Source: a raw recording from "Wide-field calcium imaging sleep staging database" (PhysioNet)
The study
A collection of widefield GCaMP recordings from 12 mice, acquired at 16.81 Hz, with each 10 s epoch scored by the authors as wake, NREM sleep, REM sleep or artefact.

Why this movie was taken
It is one recording of many in a sleep-staging collection; this minute was picked to hold a change of state if there was one, not for what the images show. It shows live calcium imaging of the whole dorsal cortex, with the front of the brain apparently up; single cells are not resolved. The authors' scores for successive 10 s epochs are NREM, NREM, NREM, awake, REM, REM. Grey level reports GCaMP signal as processed by the authors: mid-grey is baseline, white +2.0%, black -2.0%; outside the brain is black. One contrast is used throughout. The whole-brain mean appears to have been removed, so shared slow waves are hidden and regions can look opposed. There are 504 frames from 0 to 60 s (about 0.12 s apart), each the mean of 2, enlarged 4-fold. Scale, GCaMP version and mouse genotype are not stated. No stimulus is mentioned.

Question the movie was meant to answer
How is calcium activity distributed across the dorsal cortex over this minute, and does its spatial pattern or timing differ, if at all, between the scored states?

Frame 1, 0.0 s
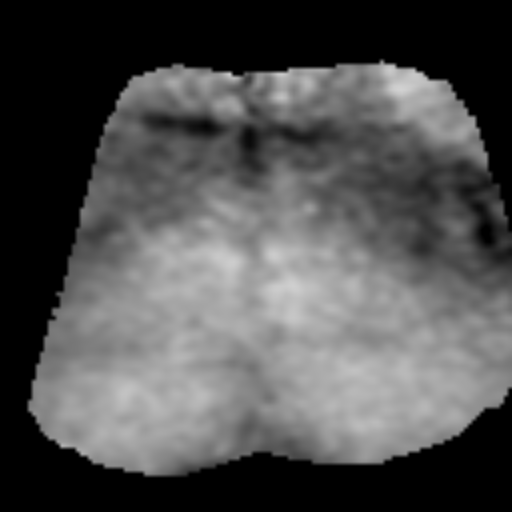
The dorsal cortex is seen here as two hemispheres, with frontal and motor areas toward the nose, somatosensory cortex behind and lateral to them, retrosplenial cortex along the midline and visual cortex at the back. GCaMP brightens when calcium enters active cells, so each patch sums many neurons, including their dendrites and axons. In NREM sleep, cortical neurons are known to alternate between depolarised, firing up states and silent down states, often as waves travelling across cortex. Waking and REM replace much of this with less synchronous activity as cholinergic and monoaminergic tone changes. The recording asks whether the regional pattern and timing shift as this mouse passes from scored NREM through brief waking into REM.

Now, in NREM, activity is divided front to back: posterior and medial parietal, retrosplenial and visual territories sit above baseline in both hemispheres, while motor and anterolateral somatosensory cortex sit below. The low is deeper in one hemisphere; it also looks more extensive there, but partly because that hemisphere is imaged farther laterally. This could be one phase of a slow wave, with frontal-lateral populations relatively silent, but a single frame cannot show travel. Because the shared mean appears removed, the low zone is only low relative to the rest. The narrow dark bands at the frontal edge and anterior midline probably follow large veins and may be residual blood signal rather than neuronal silence.

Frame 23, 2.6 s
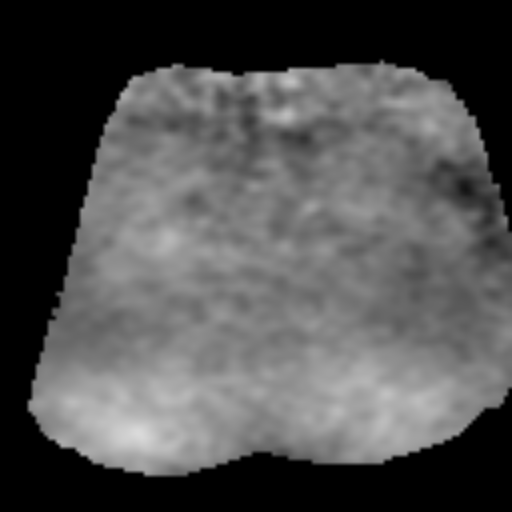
The sleeping cortex moves through several regional patterns within seconds, as expected if local populations pass between more and less active phases of NREM slow activity. The relative low in anterolateral cortex first deepens on both sides, more in one hemisphere. By 0.8 s, activity is concentrated in a bilateral band across parietal and posterior somatosensory cortex while visual cortex drops back toward baseline. Around 1.8 s, medial parietal-retrosplenial and visual territories are high again and the lateral low returns. By 2.6 s most of the difference has gone, leaving visual cortex modestly raised on both sides.

The two hemispheres largely shift together, probably through callosal and shared thalamic drive, although the low stays stronger on one side. The pattern waxes and wanes without a clear travelling front, but a wave that crossed cortex within one or two tenths of a second would be hard to recognise here, especially with the shared mean removed. The flattening means regions have become more alike, not that cortex is silent, because any shared rise or fall is hidden. The anterior midline band fades within 0.5 s, so pulsation or movement may contribute there as well as blood volume.

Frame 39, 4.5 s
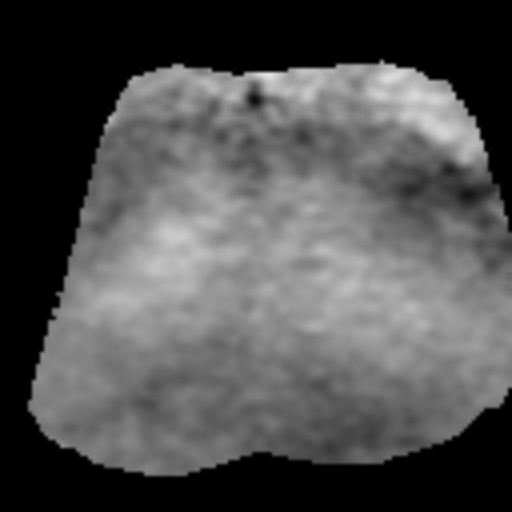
Still in scored NREM, the balance of activity reverses between visual and somatosensory-parietal cortex, probably as their populations pass through active and quiet phases at different times. Visual cortex loses its raised calcium between 3.0 and 3.6 s, while a broad bilateral territory across medial somatosensory and parietal cortex rises. Visual cortex then drops below baseline, first mainly in one hemisphere by 3.9 s and more deeply in the other by 4.5 s, so the hemispheres share the pattern but not its exact timing. The activity passes through a nearly even map rather than sweeping forward as a clear front. With the shared mean removed, part of the visual low could simply reflect activity elsewhere.

The anterolateral rim of one hemisphere also brightens steadily beside the persistent low. Its sharp border makes a vessel or movement contribution plausible alongside local neuronal activity. Whether it has a partner cannot be judged, because the matching rim of the other hemisphere lies outside the recorded field.

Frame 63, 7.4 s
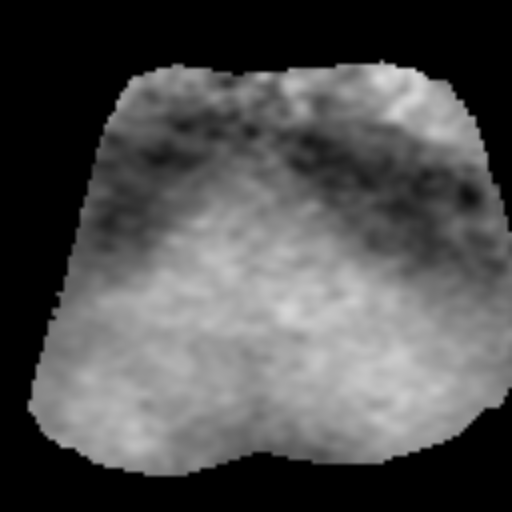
The cortex, still in scored NREM, swings back to the front-to-back division seen at the start, so this looks like a recurring configuration of NREM activity rather than a one-off event. Visual cortex first recovers toward baseline by about 6.0 s while medial somatosensory-parietal cortex stays high. Visual cortex then dips again at 6.9 s, most focally in one hemisphere. Within the next half second it rises above baseline on both sides as motor and anterolateral somatosensory cortex fall, in both hemispheres. So fast and matched a switch suggests posterior populations entering an active phase while anterolateral ones are relatively quiet, probably coordinated through callosal and thalamic connections. With the mean removed, some of the anterior drop could simply mirror the posterior rise.

The low is now nearly equal at matching points of the two hemispheres, which makes a purely local vessel or movement origin for it less likely. The bright anterolateral rim has no imaged counterpart to compare with, so its source is still uncertain.

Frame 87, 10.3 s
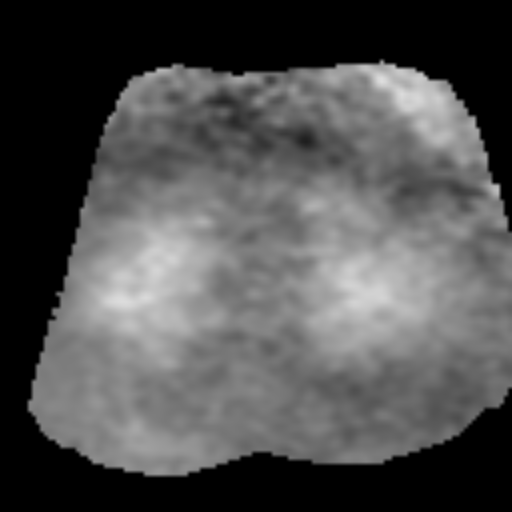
Still in scored NREM, the cortex holds the front-to-back division for over a second, then activity condenses into matching centres in the two hemispheres. Motor and anterolateral somatosensory cortex stay low through 8.8 s, with the low varying in depth. By 9.3 s posterior retrosplenial and medial visual cortex drop below baseline while more lateral territories stay raised, so the posterior active zone splits along the midline. By 10.3 s calcium is highest in posterior somatosensory-parietal cortex on both sides, and visual cortex has fallen, further in one hemisphere. The anterolateral low has shrunk toward frontal-motor cortex, and the midline dip has partly recovered.

Paired somatosensory-parietal populations are probably entering an active phase together, linked by callosal and thalamic input, as visual and retrosplenial populations leave theirs. The arrangement resembles the band at 0.8 s, supporting recurring NREM configurations. The centres strengthen largely in place rather than behind a travelling front, though mean removal may exaggerate the surrounding lows.

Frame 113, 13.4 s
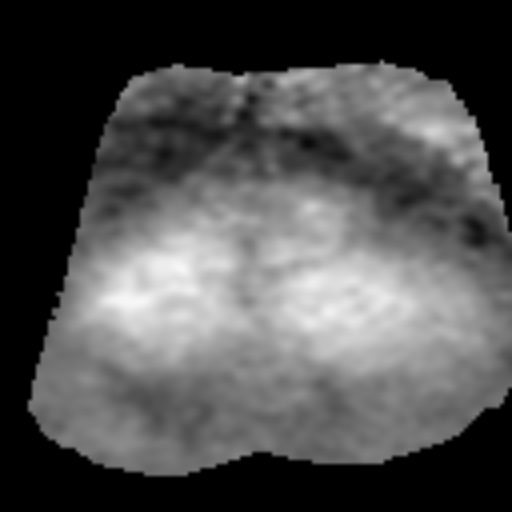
Still in scored NREM, the cortex holds one configuration for about 3 s instead of switching to another, and it strengthens in steps. Paired posterior somatosensory-parietal populations stay the most active. Their calcium spreads into a weaker, broader zone that joins across the midline at 11.8 s, recovers by 12.3 s and is strongest and widest at 13.4 s. Motor and anterolateral cortex fall sharply on both sides at 12.3 s, ease at 12.9 s and fall again. Visual cortex does not rejoin the active zone; small matching lows appear there in both hemispheres at 11.8 and 12.9 s.

This waxing in place suggests repeated active phases in the same linked populations, probably through callosal and thalamocortical loops, with no clear travelling front. Because the mean is removed, the deeper frontal low may partly mirror the parietal rise. The thin midline dip at 13.4 s could be the sagittal sinus rather than quieter retrosplenial neurons.

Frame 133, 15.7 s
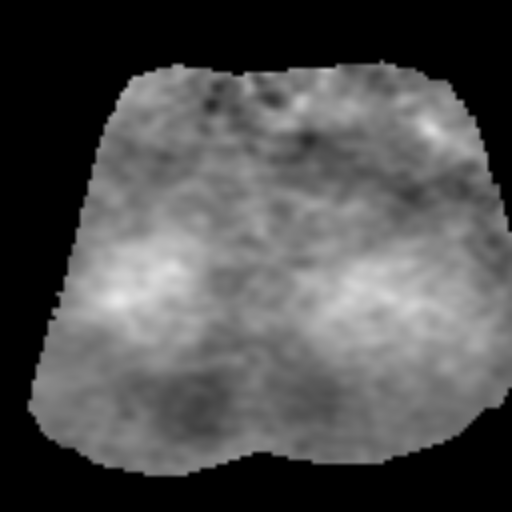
Still in scored NREM, the cortex lets its long-held configuration subside, probably as the paired somatosensory-parietal populations fire less together. Their calcium draws back from the medial territory first, falling by about half between 13.7 and 14.6 s. The lateral centre of one hemisphere weakens with it, while the other holds its strength to 14.6 s; both remain active, though weaker, at 15.7 s. Motor cortex recovers toward baseline unevenly, with the low lifting earlier in one hemisphere and staying deep in the other through 14.9 s.

Visual cortex follows a different rhythm. Paired medial lows appear at 13.7 and 14.2 s, largely vanish by 14.6-14.9 s and return by 15.4 s, always deeper in one hemisphere. Because they return while the parietal centres are weaker than before, mean removal alone explains them poorly. Visual populations on both sides are probably dipping in and out of relatively quiet phases at a slow-wave pace, superimposed on the slower parietal decline. The pattern fades in place, without a clear travelling front.

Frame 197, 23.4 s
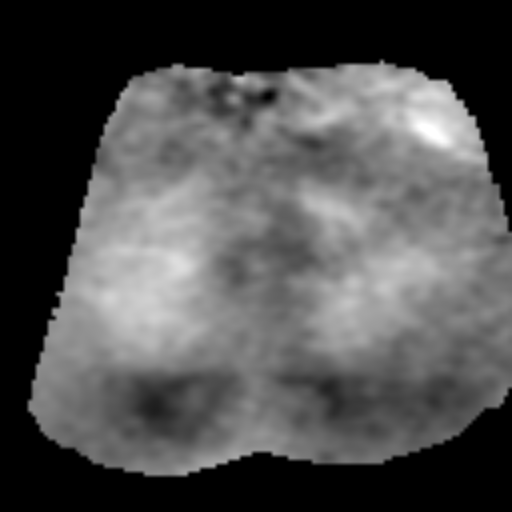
Still in scored NREM, the cortex brings its somatosensory-parietal configuration back, so the decline at 15.7 s was a pause rather than its end. Paired centres regain strength by 17.1 s and stay strong to about 19.3 s, while motor and anterolateral cortex are low on both sides. Within that phase, visual populations drop together into sharply bounded bilateral lows, from about -0.5% at 17.5 s to -1.4% at 19 s, then recover partly by 20 s. A small anteromedial sensorimotor focus also stands out in one hemisphere at 17.5-18.7 s. The parietal centres scarcely change during the visual drop, so it is unlikely to be only a mirror of them. Callosal and thalamocortical loops probably coordinate these paired phases.

By 22.1 s the parietal activity has shrunk to compact lateral centres. By 23.4 s these weaken, more in one hemisphere, and medial cortex between them dips below baseline. Motor cortex returns toward baseline while visual cortex stays low on both sides, more widely in one hemisphere. The anterolateral rim brightens further, its source still unclear.

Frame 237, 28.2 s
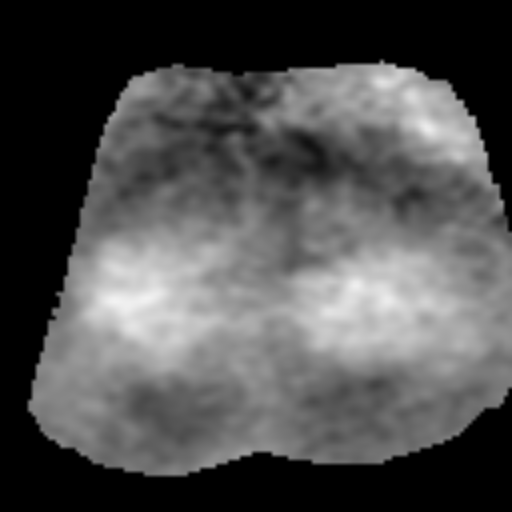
Still in scored NREM, the cortex briefly shifts activity forward and then returns to its familiar map. From 23.7 to about 26.5 s anterior sensorimotor cortex rises on both sides, to about +1% in one hemisphere and less in the other, as the motor low lifts and the parietal centres weaken. This could be a local active phase or a micro-arousal within a 10 s NREM score; no EEG or movement trace is shown to tell them apart. Visual cortex eases slightly at 24.2 s and then sinks into bilateral lows, deepest at about 25.4 s.

By 27.3 s the anterior activity has gone and the motor and anterolateral low is returning; by 28.2 s it forms a deep band across both hemispheres. Over the same interval the visual lows grow shallower and the parietal centres strengthen again. Because visual cortex rises together with the parietal centres, mean removal alone cannot explain its change, though it may deepen the motor low. Motor and visual populations therefore probably enter quiet phases on separate schedules. The 28.2 s map resembles that near 17.5 s, so with scored waking due at 30 s cortex shows a familiar NREM configuration rather than a distinct new one.

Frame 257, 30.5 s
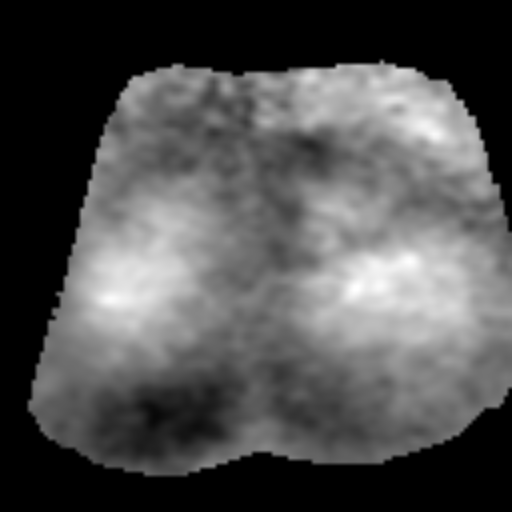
The cortex crosses into the epoch scored awake without an abrupt reorganisation. Visual populations become relatively quieter, especially in one hemisphere, while paired somatosensory-parietal populations stay active. The visual low eases slightly at 29.3 s, then deepens stepwise through 29.7, 30.2 and 30.5 s, with a much weaker partner opposite. The parietal centres peak at 29.7 s, more strongly in the hemisphere with the shallower visual low, so part of the fall could reflect mean removal. Yet the visual low keeps deepening as that peak subsides, which favours a real, unequal drop in visual activity.

By 30.2-30.5 s the motor low has eased and activity reaches farther forward into somatosensory cortex on both sides, while medial parietal cortex dips. This could be early arousal recruiting sensorimotor circuits, but the visual change begins before 30 s, and both the visual lows and the forward spread have a precedent in NREM at about 24-25 s. Continued NREM dynamics explain it equally well, since a 10 s score does not time the awakening.

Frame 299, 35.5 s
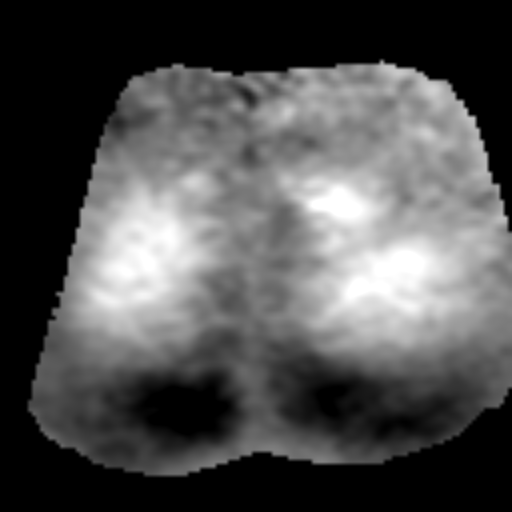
In the epoch scored awake, the cortex keeps its paired somatosensory-parietal activity and drives anterior sensorimotor cortex more strongly on both sides. In one hemisphere this is a compact anteromedial focus, probably in limb somatosensory or adjoining motor cortex. It was already present in NREM, weakens at 32.2 s, returns by 33.0 s and is strongest at 35.5 s, at about +1.8%. The opposite hemisphere also rises, to about +1.4%, but as a broader, more lateral territory continuous with its somatosensory-parietal centre. Motor cortex in front stays closer to baseline than the deep band at 28.2 s. Arousal, with body or whisker movement, could drive these sensorimotor populations, but no behaviour is shown to test this.

Visual cortex stays relatively quiet on both sides, then falls sharply between 34.7 and 35.5 s to about -2%, with the previously weaker low nearly matching its partner. The sensorimotor centres rise at the same time, so mean removal probably exaggerates the opposition. The bright anterolateral rim fades after 31.4 s, its source still unresolved. The waking pattern thus looks like a gradual modification of the NREM map rather than a replacement.

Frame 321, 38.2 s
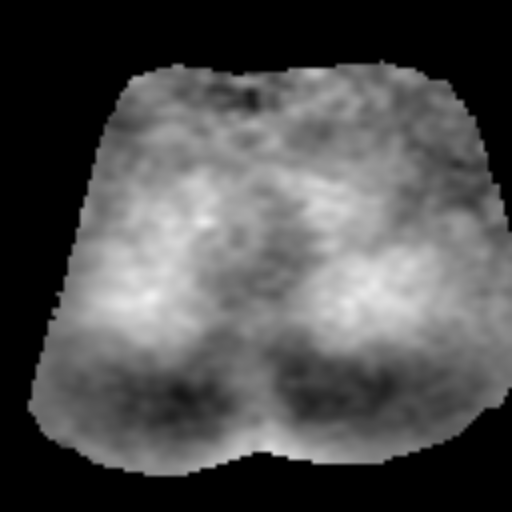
In the epoch scored awake, the cortex relaxes its strong sensorimotor-visual division, but the regions do so on different schedules. Visual populations begin recovering within half a second, and their lows are shallower by 36.0-36.9 s, although they never reach baseline. The anteromedial focus instead stays strong until 36.9 s and then fades through 37.3 and 37.7 s, while the somatosensory-parietal centres decline more gradually. This staggering makes it unlikely that the visual low merely mirrored the anteromedial focus. A burst of limb or body-related input lasting a few seconds may be ending, though no movement record can confirm it. By 38.2 s weaker activity reaches forward on both sides, so the focus has become less one-sided.

Anterolateral cortex beside the focus darkens abruptly at about 36.5 s in patches along the edge of the recorded field, then smooths and partly recovers. This part of the edge has no imaged counterpart opposite, and so abrupt and patchy a change could be movement or vascular signal as readily as neuronal quieting. The posterior midline rises from about -0.4% at 37.0 s to +0.5% by 38.2 s. Retrosplenial neurons and the overlying sinus both lie there, so its source is uncertain.

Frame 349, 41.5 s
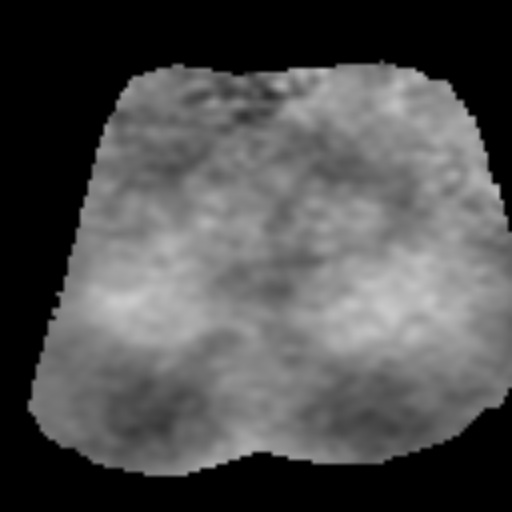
The cortex crosses from the epoch scored awake into REM by evening out its regional differences, with no abrupt switch at 40 s. The anteromedial sensorimotor focus fades first, to about a quarter of its peak by 39.2 s, so the presumed limb- or body-related drive has ended or paused before the scored boundary. The somatosensory-parietal centres weaken more slowly on both sides. Visual populations stay low through 39.2 s, then recover unequally: one hemisphere nears half its earlier depth by 40.4 s while the other lags, and by 41.5 s the two are shallower and matched. The shared mean is hidden, so this flattening means regions are more alike, not that cortex is quieter.

By 41.5 s oblique lows reappear in motor cortex on both sides, a faint echo of the NREM band. Retrosplenial cortex beside the midline climbs from below baseline to about baseline, and the posterior midline stays raised (+0.8% at 38.8 s, +0.4% at 41.5 s). This is compatible with the retrosplenial rise reported in REM by other widefield work (PMC9653484), but it begins before the REM score and sinus signal is not excluded. The dark anterolateral spot flickers, present at 38.7 s, gone at 38.9 s, back at 39.3 s and clear by 39.9 s, which favours movement over neuronal quieting.

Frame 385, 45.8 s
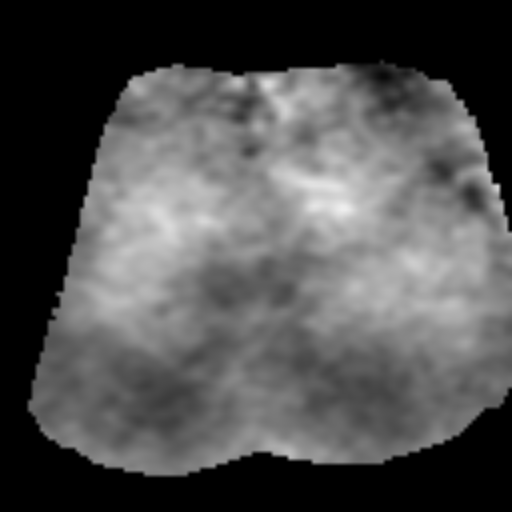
In scored REM, cortex moves its relative activity forward from somatosensory-parietal into anterior sensorimotor territory. The motor lows largely lift by 42.9 s as the anteromedial focus returns in the same hemisphere as during scored waking. It weakens at 43.7 s, then recovers to about +1.3% at 45.8 s, while the opposite hemisphere rises to about +0.9% in a broader, more lateral zone. Meanwhile the parietal centres peak near 43.2-43.8 s and weaken. The focus is therefore shared by scored sleep and waking. Limb twitches in REM could feed these circuits, as could internally generated activity, but movement is not shown.

Visual populations deepen their lows to 43.3-43.7 s, ease by 45.1 s, then dip modestly again while the anterior focus keeps strengthening. Medial parietal cortex stays relatively low and falls further by 45.8 s. The posterior midline, where retrosplenial cortex lies, rises to about +0.6% for less than a second near 44.2 s, too brief and too close to the large sinuses to call a clear REM-type activation. Patchy dark spots at the frontal and anterolateral edge fall where the other hemisphere is not imaged; their irregular, brief form still favours movement or vascular signal.

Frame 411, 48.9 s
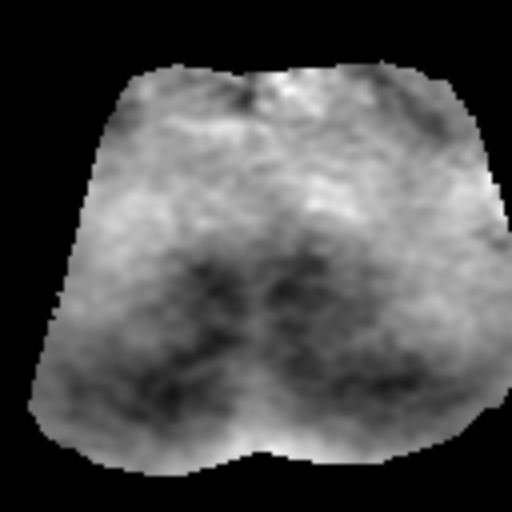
In scored REM, cortex drives a strong but brief burst of anterior sensorimotor activity, then settles into a broader reversal of the NREM front-to-back division. The anteromedial focus intensifies within half a second by 46.5-46.9 s and holds to 47.8 s. A more lateral partner in the other hemisphere rises with it and reaches nearly the same strength by 47.8 s; both drop by 48.4 s. Visual lows deepen with the onset but ease by 47.8 s while the foci are still strong, so they are not simply their mirror.

Beside the focus, signal at the edge of the field falls off-scale for about half a second around 47.8 s, too deep and sharp-edged for neuronal quieting. Something moving across the view, perhaps whiskers or a limb, is plausible, and a REM twitch or brief arousal could also feed the foci; a similar off-scale patch occurs at this edge while the same mouse is scored awake in another recording.

By 48.9 s motor cortex is above baseline on both sides, while medial parietal and visual lows join into matching arcs. The posterior midline jumps from about -0.2 to +0.8% within half a second as the foci drop, which could be retrosplenial activity or sinus and movement signal. Other widefield work finds motor cortex suppressed and retrosplenial and visual cortex most active in REM (PMC9653484), so this anterior-high map is not the usual REM picture.

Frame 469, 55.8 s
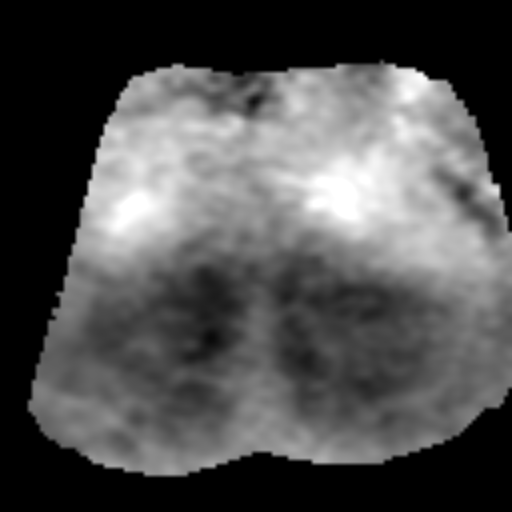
In scored REM, cortex holds the reversed map for about 7 s and then strengthens it, so it outlasts the brief burst near 47 s. The contrast softens from 50.1 to 53.6 s. Anterior sensorimotor populations swell briefly on both sides at about 54.1 s, subside, and then surge together into two foci between 55.4 and 55.8 s, doubling to nearly +2%. So abrupt and paired a rise suggests a shared drive, from twitches, a brief arousal or internal activity. The partner lies more laterally than the recurring anteromedial focus, so the two may represent different body parts rather than simple callosal mirrors. Posterior somatosensory-parietal cortex, the most active zone in NREM, is now among the lowest; the low moves forward from visual cortex by 54.6 s, then deepens and spreads back. Mean removal may exaggerate this contrast.

The lateral edge that went dark near 47.8 s flares off-scale bright from about 49.9 to 52.4 s, while the more frontal rim that was bright in NREM drops below baseline. Opposite off-scale signals at one place within 2-3 s favour movement or an optical edge effect over cortical activity. The posterior midline stays raised to about 54.6 s and then fades, so a retrosplenial contribution earlier in this interval remains possible but unproven.

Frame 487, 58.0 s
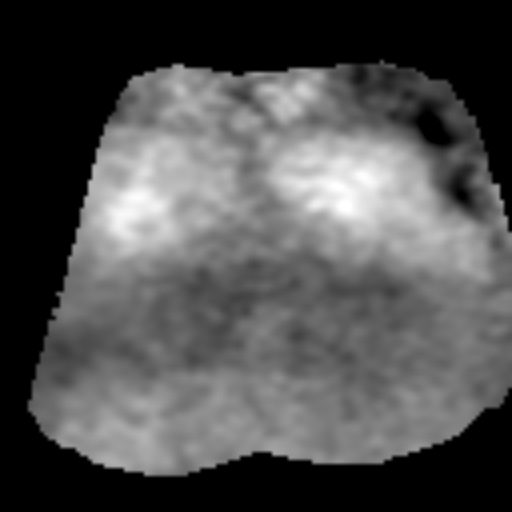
In scored REM, cortex lets the reversed map relax, with visual populations recovering before the anterior sensorimotor foci have faded. The foci are widest near 56.0 s, then shrink together in place until about 57.7 s while staying well above baseline. This decline over nearly 2 s probably reflects tapering of a shared drive, whether twitch-related feedback or internally generated activity.

The posterior low lifts from the back forward, leaving a shallow parietal band. Visual cortex recovers first in one hemisphere, from about 56.0 s, and reaches or slightly exceeds baseline there by 58.0 s; the other holds its low to 56.5 s and is still slightly below. Mean removal can explain part of the joint softening, but not this regional and one-sided order. Retrosplenial cortex beside the midline does not rise with it.

Beside the stronger focus, two anterolateral lows deepen nearly in place, one approaching the display limit by 57.6-58.0 s. Staying put argues against a passing whisker, but they occupy the edge strip where off-scale flicker occurred, so increased blood volume in vessels and tissue movement both remain possible.

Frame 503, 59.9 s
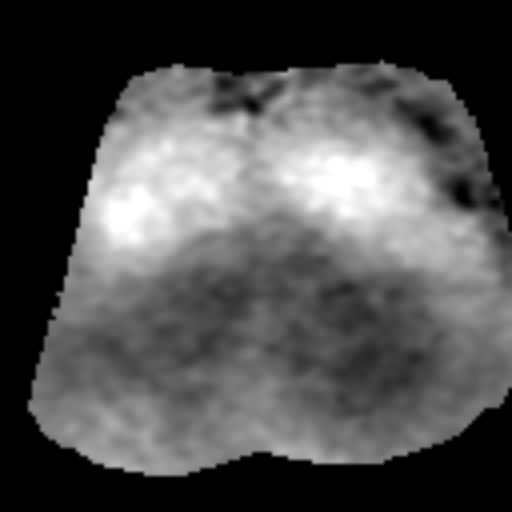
In scored REM, cortex rebuilds the reversed map, so the relaxation at 58.0 s was a pause, as NREM's configuration also paused and returned. Parietal populations fall by about 0.3% on both sides between 57.9 and 58.2 s, while anterior sensorimotor activity grows more slowly, largely over the next half second and then to about 59.5 s. That difference in timing argues against the low being only a mirror created by mean removal. Activity also spreads medially between the focus and midline in the hemisphere with the more lateral focus, so more motor territory is probably recruited by a renewed twitch-related or internal drive. Visual cortex stays near baseline farthest back, but the low extends into it on both sides by 59.9 s, more in one hemisphere. The anterolateral lows stay in place, which fits vessels but not exclusively; the frontal midline low is probably venous too.

Over the minute, relative activity moves from posterior somatosensory-parietal cortex in NREM to anterior sensorimotor cortex in REM. Most of that shift happens inside scored REM, between about 44 and 49 s, while the waking map still closely matches the NREM map before it. One transition cannot show that state caused this. The posterior midline is relatively raised in parts of REM, but a clear retrosplenial activation is not established.

